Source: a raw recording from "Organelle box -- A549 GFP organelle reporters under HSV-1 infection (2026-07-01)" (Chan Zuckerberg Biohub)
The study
Live A549 human lung adenocarcinoma cells, each well carrying one GFP-tagged organelle marker, are left uninfected or infected with mCherry-tagged herpes simplex virus 1 (HSV-1) at MOI 3 and imaged on a spinning-disk confocal.

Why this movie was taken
It is one of many fields in a collection recording organelle markers with and without infection; it was not chosen for what it shows and may be uneventful. This field is from infected well B6; 16 fields of this well and 9 of uninfected well A6 were filmed with this marker. Top left: GFP-CLTA (clathrin-coated vesicles), a maximum projection that may not span the cells' whole depth. Top right: label-free phase reconstructed from brightfield, one plane. Bottom left: viral mCherry, which fills infected cells, one plane. Bottom right: Hoechst (DNA), one plane. Seven frames, at 0, 3, 6, 9, 12, 15 and 18 h after virus was added; 0.351 µm per pixel. Cells can move, divide or detach unseen between frames. Fluorescence is shown at fixed contrast with gamma 0.7, and the brightest parts can saturate; bleaching, drift and focus are uncorrected.

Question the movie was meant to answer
Do the CLTA signal, cell shape, viral mCherry and DNA stain change over 18 h after virus addition and, if so, when and in which cells?

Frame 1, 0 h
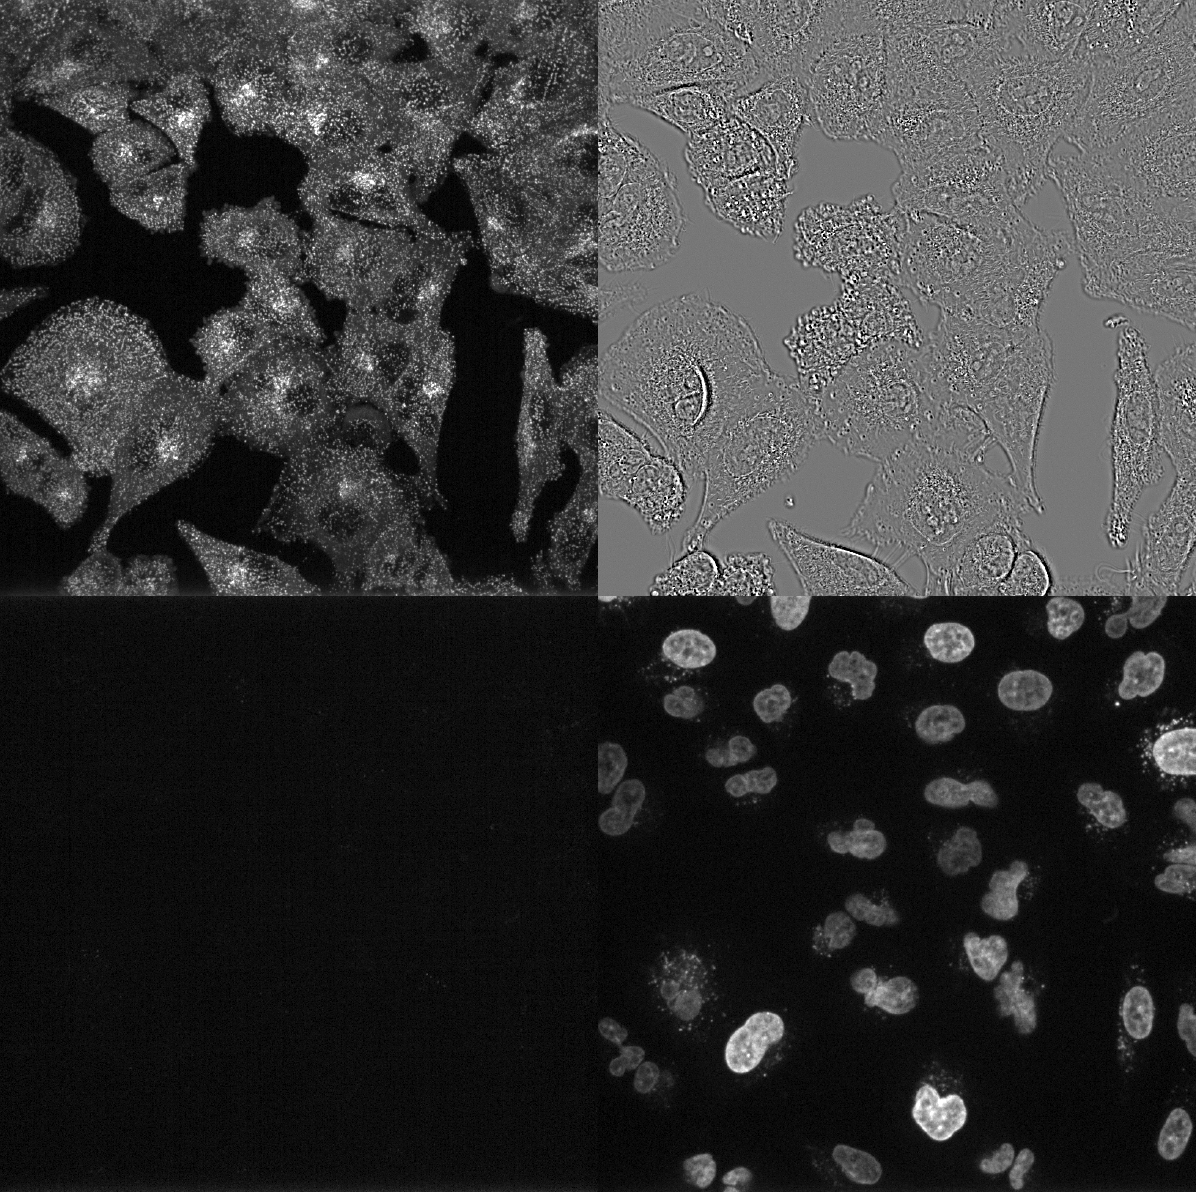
These A549 cells are running normal clathrin traffic, and the virus has not yet produced detectable protein. Clathrin coats bud vesicles from the plasma membrane, trans-Golgi network and endosomes, and light chain A (CLTA) cycles between these coats and a cytosolic pool. GFP-CLTA fits that division: scattered puncta across each cell are probably mostly surface pits and endosomes, the dense cluster beside many nuclei is probably Golgi and recycling-endosome clathrin, and the haze between them is probably unassembled protein, although the projection cannot assign depth.

The experiment asks what HSV-1 does to this system. From other work, incoming capsids deliver DNA to the nucleus, viral genes are expressed in sequence, and replication compartments displace host chromatin while glycoproteins and envelopment draw on Golgi and endosomal membranes. At MOI 3, about 95% of cells should receive an infectious particle if delivery is random.

At 0 h viral mCherry is at background; its few faint specks could be autofluorescence or particles. Most cells are flat and spread in partly confluent sheets, with a few more compact, granular ones. Many nuclei are already lobed or fragmented-looking, so this shape cannot later be read as infection. Hoechst specks around some nuclei are probably dye in lysosomes, though mitochondrial DNA is possible.

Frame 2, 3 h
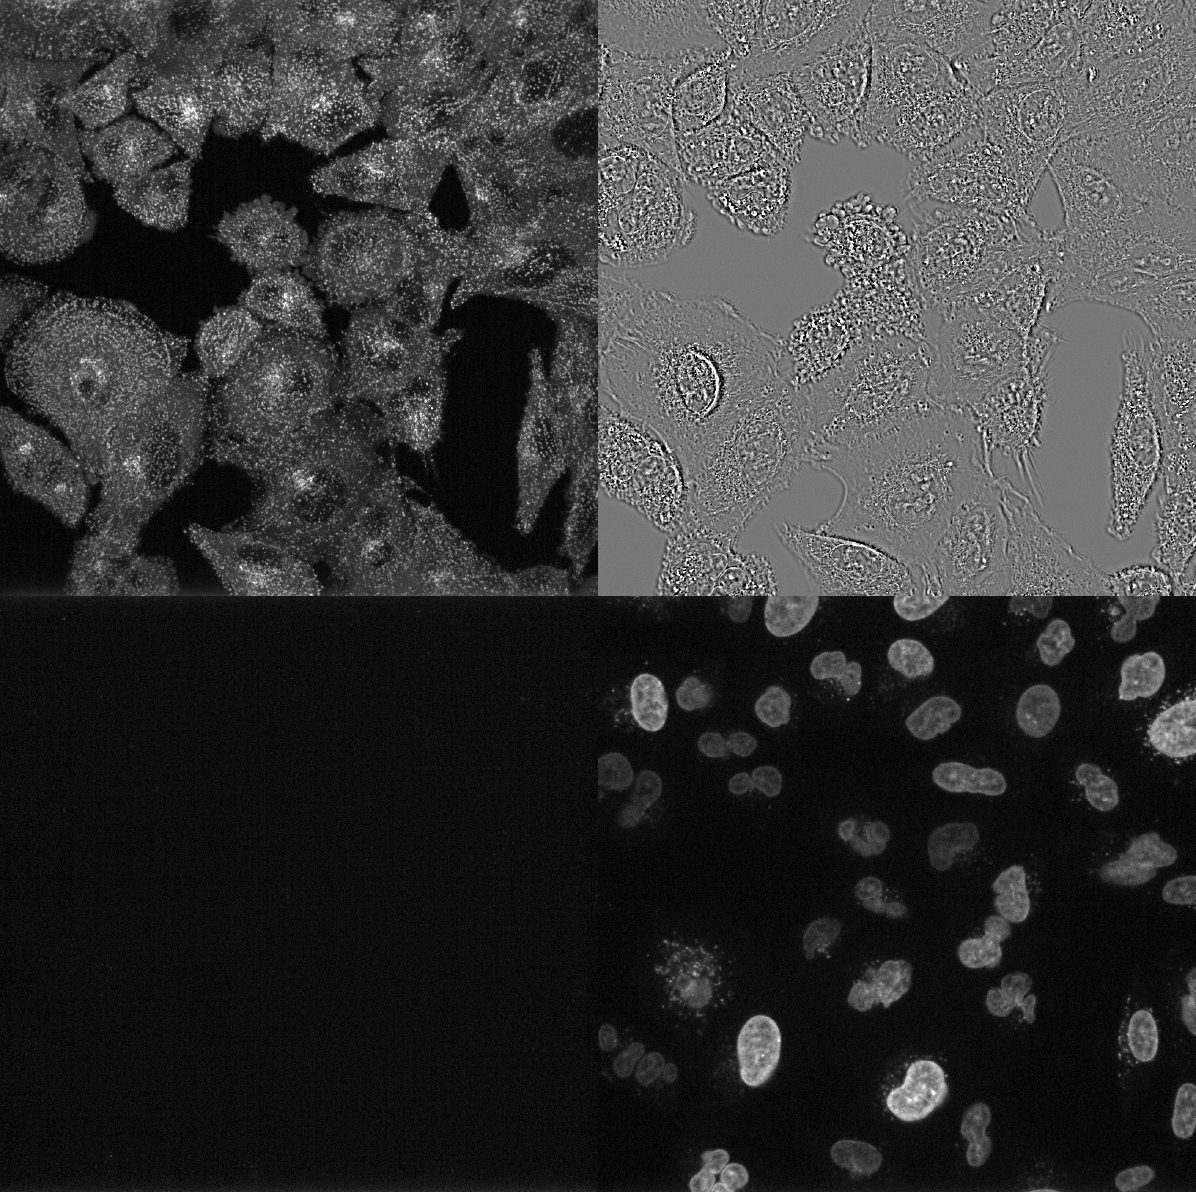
The cells are still moving and trafficking clathrin normally at 3 h, and infection, if under way, is still hidden. Viral mCherry remains at background in every cell. That does not rule out entry: in other work immediate-early HSV-1 transcription begins within the first hours, but a reporter must be made, mature and accumulate before it shows, and this one's promoter is not given.

GFP-CLTA still marks scattered puncta and clusters beside many nuclei. Several clusters look looser or dimmer, and the large spread cell now has a ring-like one; Golgi rearrangement, cell movement or bleaching could explain this.

Cells crawl and spread into some gaps, while one on the right side of the central group pulls in its edge and leaves retraction fibres. One compact cell, already granular at 0 h, now bears rounded blebs, probably cortical stress that predates any viral effect. Nuclei shift and turn, and some look smoother, but focus could do that; none shows clear chromatin displacement.

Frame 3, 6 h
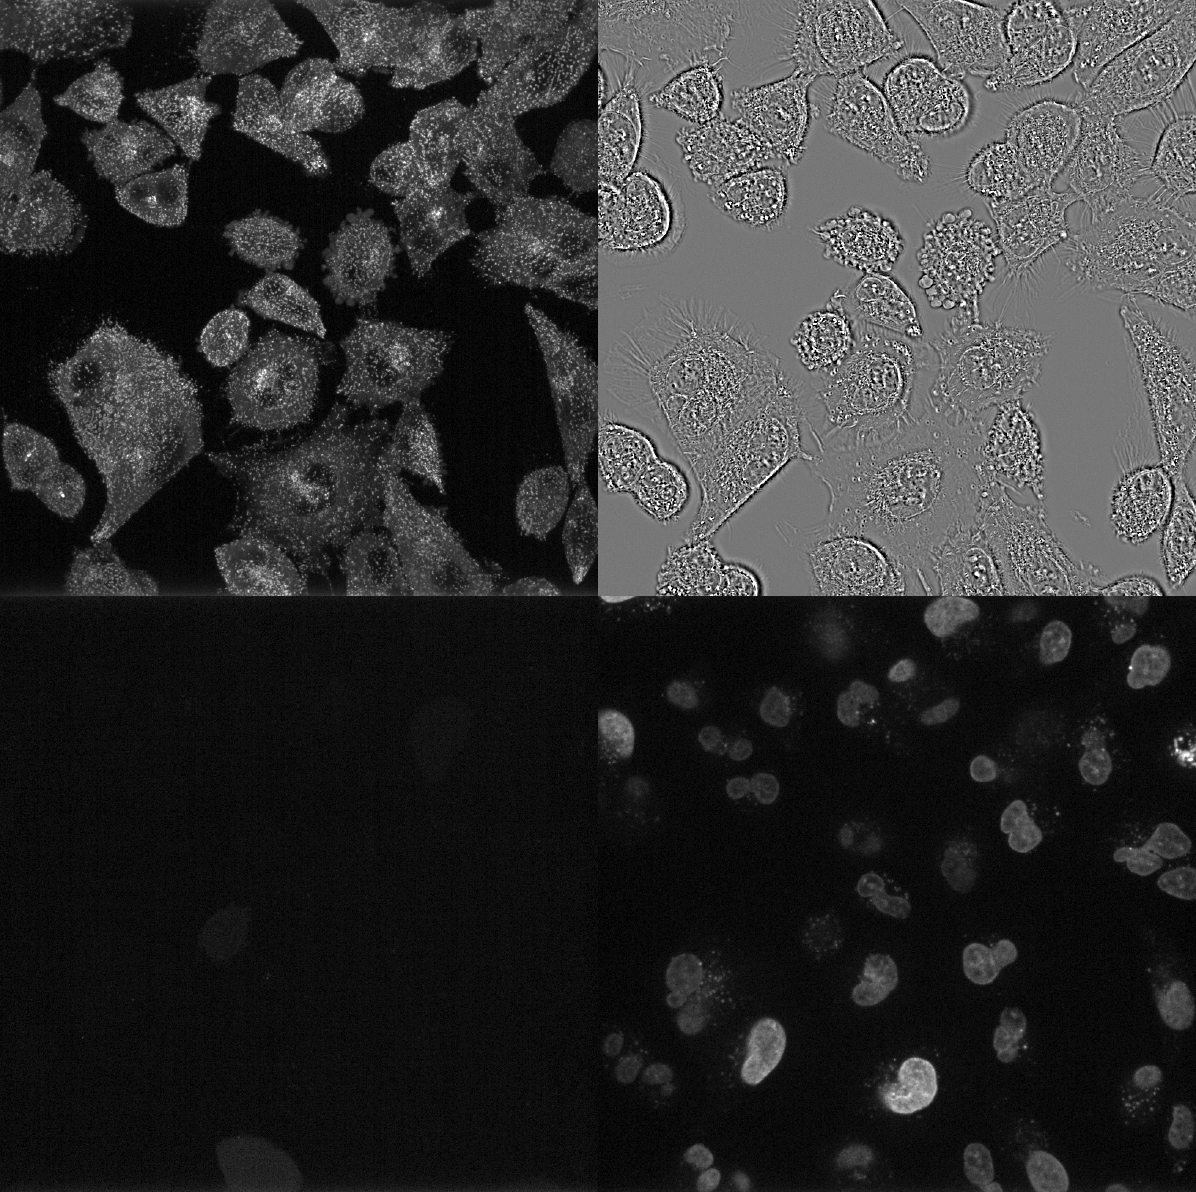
Infection now shows as made protein: faint viral mCherry fills three cells, clearest in one at the bottom edge, then the compact oval cell in the central group, with a dimmer one in the upper right. Enough reporter has therefore accumulated by 6 h in a minority.

Many more cells are pulling in, and cell cover falls from about 78% to 58% of the field. Sheets separate, edges leave retraction fibres, and the formerly spread neighbour of the blebbing cell has rounded and now blebs too. The uninfected well, filmed in the same way, keeps spreading over this interval, so imaging alone is an unlikely cause. These are probably infected cells below detection or cells responding to the inoculum, though a difference between single wells cannot be excluded.

CLTA puncta persist and look denser in contracted cells, probably because these are thicker in projection. Blebs hold mainly diffuse CLTA, as expected of cytosol-filled protrusions. The large spread cell at the left has already shrunk and lost its ring-like cluster, while the spread lower-central cell keeps a bright one. Nuclei dim more than in the uninfected well, probably partly because rounding lifts them out of focus; clear chromatin displacement is still absent.

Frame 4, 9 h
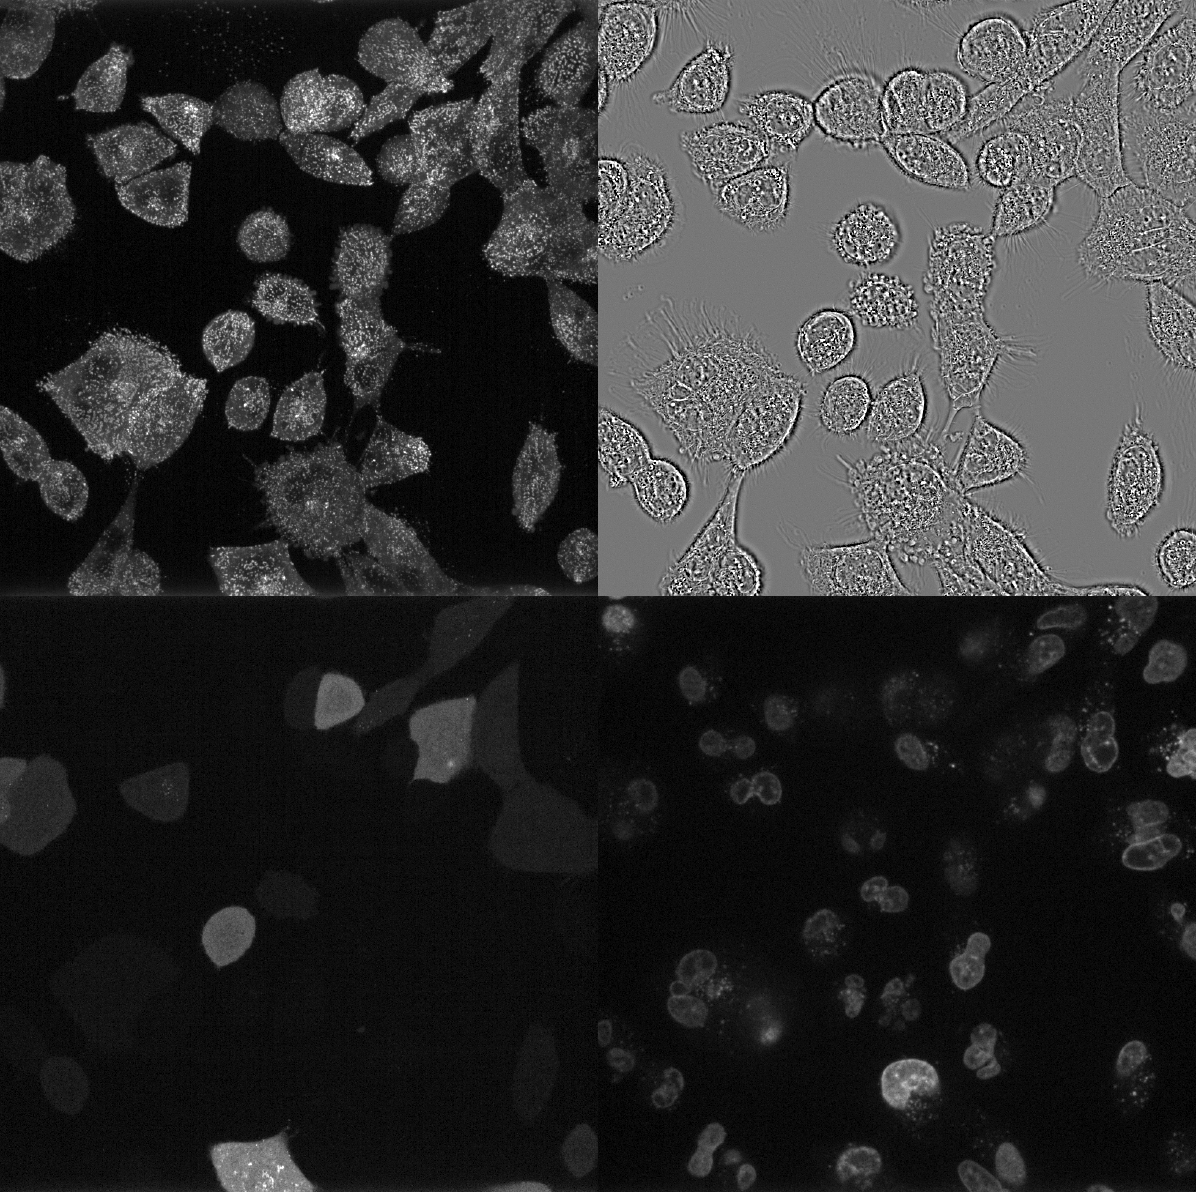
Viral gene expression is now spreading through the population, but very unevenly. Viral mCherry is strong in four cells: the three faint at 6 h, plus one in the upper pair that was near background then. At least a dozen more glow dimly, and many remain at background. Genome dose, timing of entry and permissiveness probably set this stagger; even at MOI 5, onset in other cells varied by more than 3 h [PMC5671993].

Contraction does not track the reporter. The large spread cell at the left, already shrunken at 6 h, is only now faintly positive, so its contraction came before detectable viral protein. The spread lower-central cell pulls in, starts to bleb and loses its CLTA cluster with mCherry still at background, and cells in the central group compact at or barely above it. The strongly positive bottom cell stays angular and spread. The larger blebbing cell probably partly recovered.

The bottom cell's CLTA puncta look coarser, perhaps remodelled endosomes or Golgi fragments, and it also contains bright mCherry spots of unknown identity.

Several reporter-positive cells now show nuclei with brighter Hoechst rims and darker interiors. This fits host chromatin pushed outward by replication compartments, though a focus shift could contribute.

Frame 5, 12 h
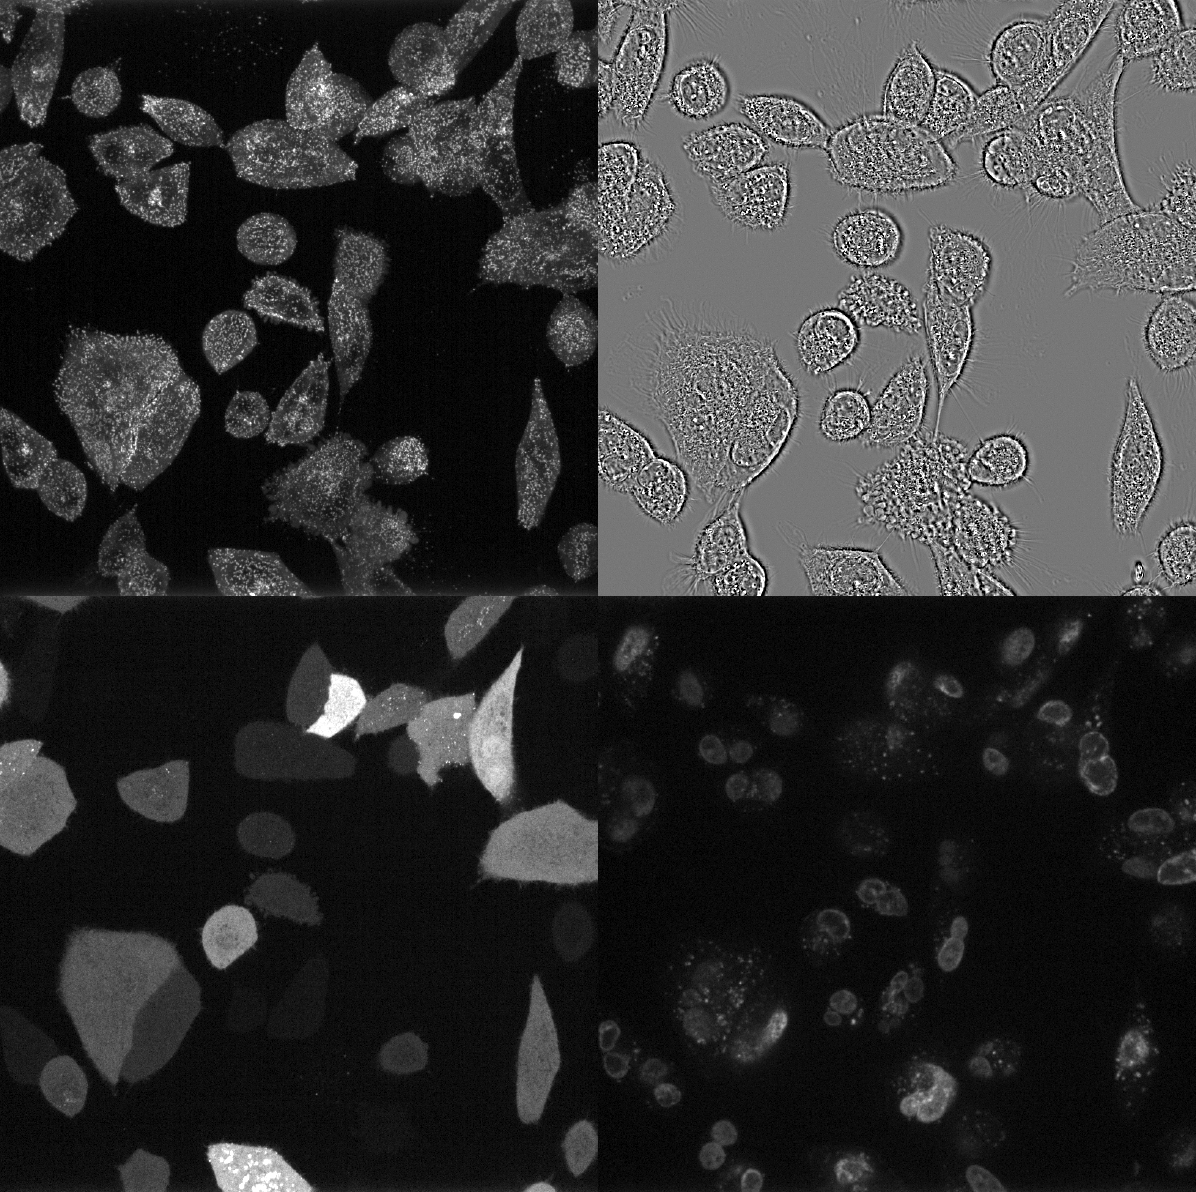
Viral gene expression has moved from a minority to most of the population: many cells dim or negative at 9 h now fill with viral mCherry. Start time does not set the level. The tall cell in the upper-right sheet rises more than tenfold, overtaking its earlier-positive neighbour, which only about doubles and shows bright mCherry spots; the strong cell of the upper pair climbs about fourfold and becomes the brightest. Newly faint cells could be slow first-round infections or, less likely this early, targets of new virions.

The large spread cell at the left is now clearly positive and its partner follows at about half that level. Yet the heavily blebbing lower-central cell has no clear diffuse mCherry, although a few mCherry spots now lie within it, and the contracted central column stays at background. Strong reporter expression is therefore not required for these shape changes. The spots could be engulfed material from neighbours or incoming particles.

CLTA puncta persist even in bright cells, suggesting that coats still assemble, though not that traffic is normal. Hoechst rims remain in several nuclei; others are dim, perhaps from focus.

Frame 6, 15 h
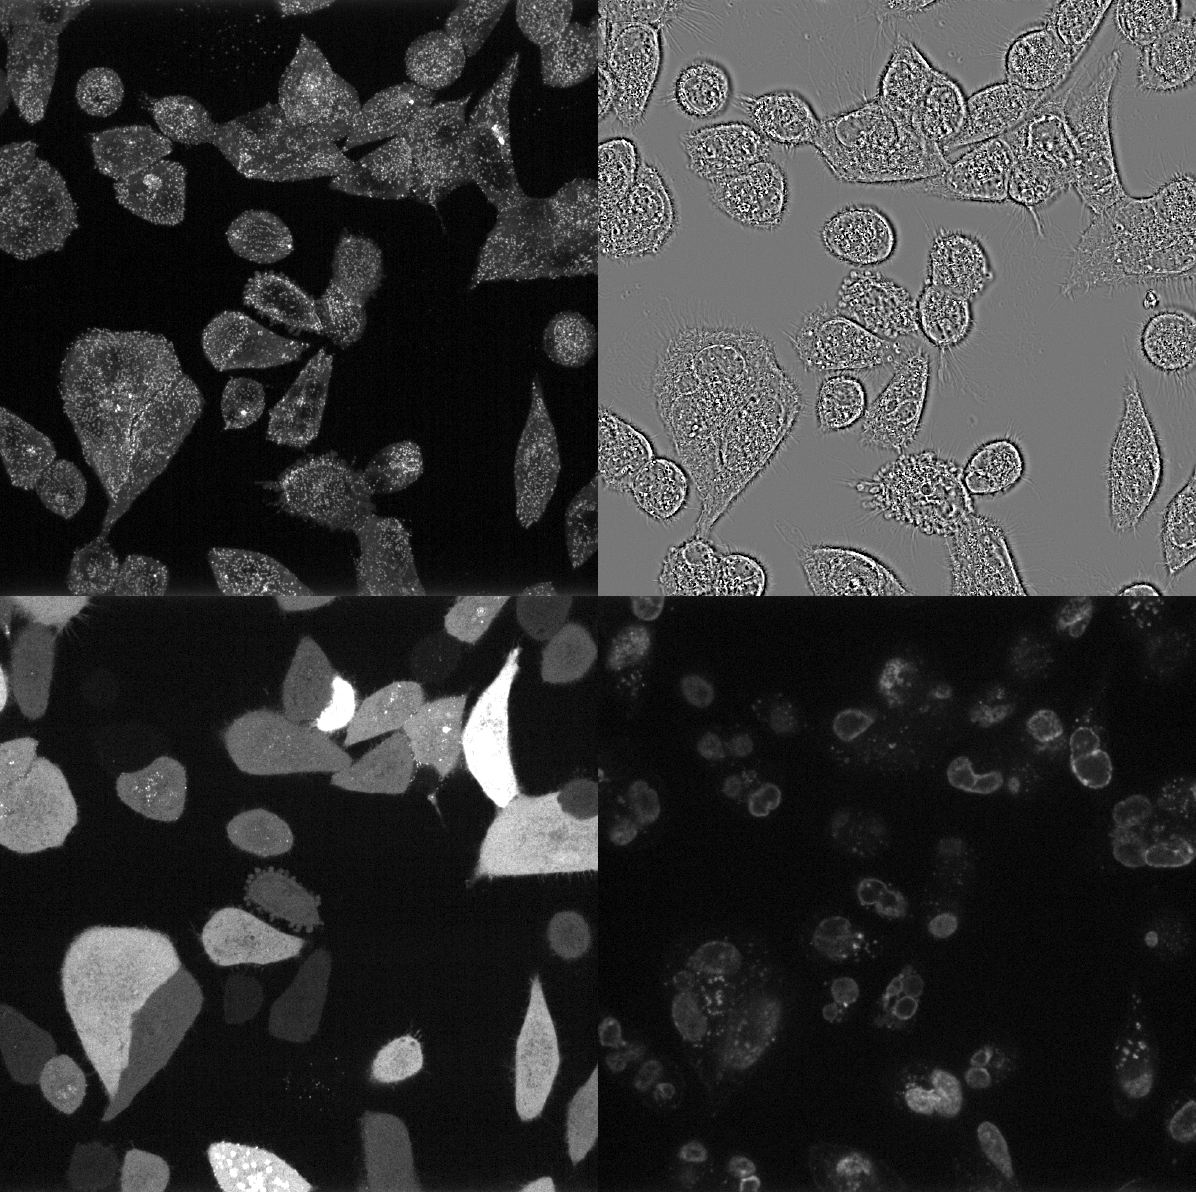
Infected cells are now accumulating viral protein quickly, and the late starters are catching up. The wide upper-sheet cell rises about fourfold and the small cell beside the blebbing one about sixfold, while the tall upper-right cell saturates. The earliest positives, by contrast, gain little more. The large spread cell and its partner each roughly double or more, but the partner stays far dimmer, and the sharp boundary between them argues against fusion.

Shape still does not follow reporter level. The compact oval cell, among the first positives, spreads into a teardrop, so its rounding was reversible despite strong viral expression. The central column instead contracts into two rounded cells at mCherry background. The lower-central cell keeps blebbing and gains more mCherry spots while its diffuse signal is barely above background.

CLTA puncta persist, and the tall upper-right cell gains a bright perinuclear cluster. In one upper-left cell, mCherry spots increase between and over the nuclear lobes, mostly beside rather than on its compact CLTA cluster; endosomes, Golgi-derived compartments or nuclear assemblies are all possible. Rimmed nuclei are clearer in the upper sheet, supporting chromatin displacement, though focus contributes.

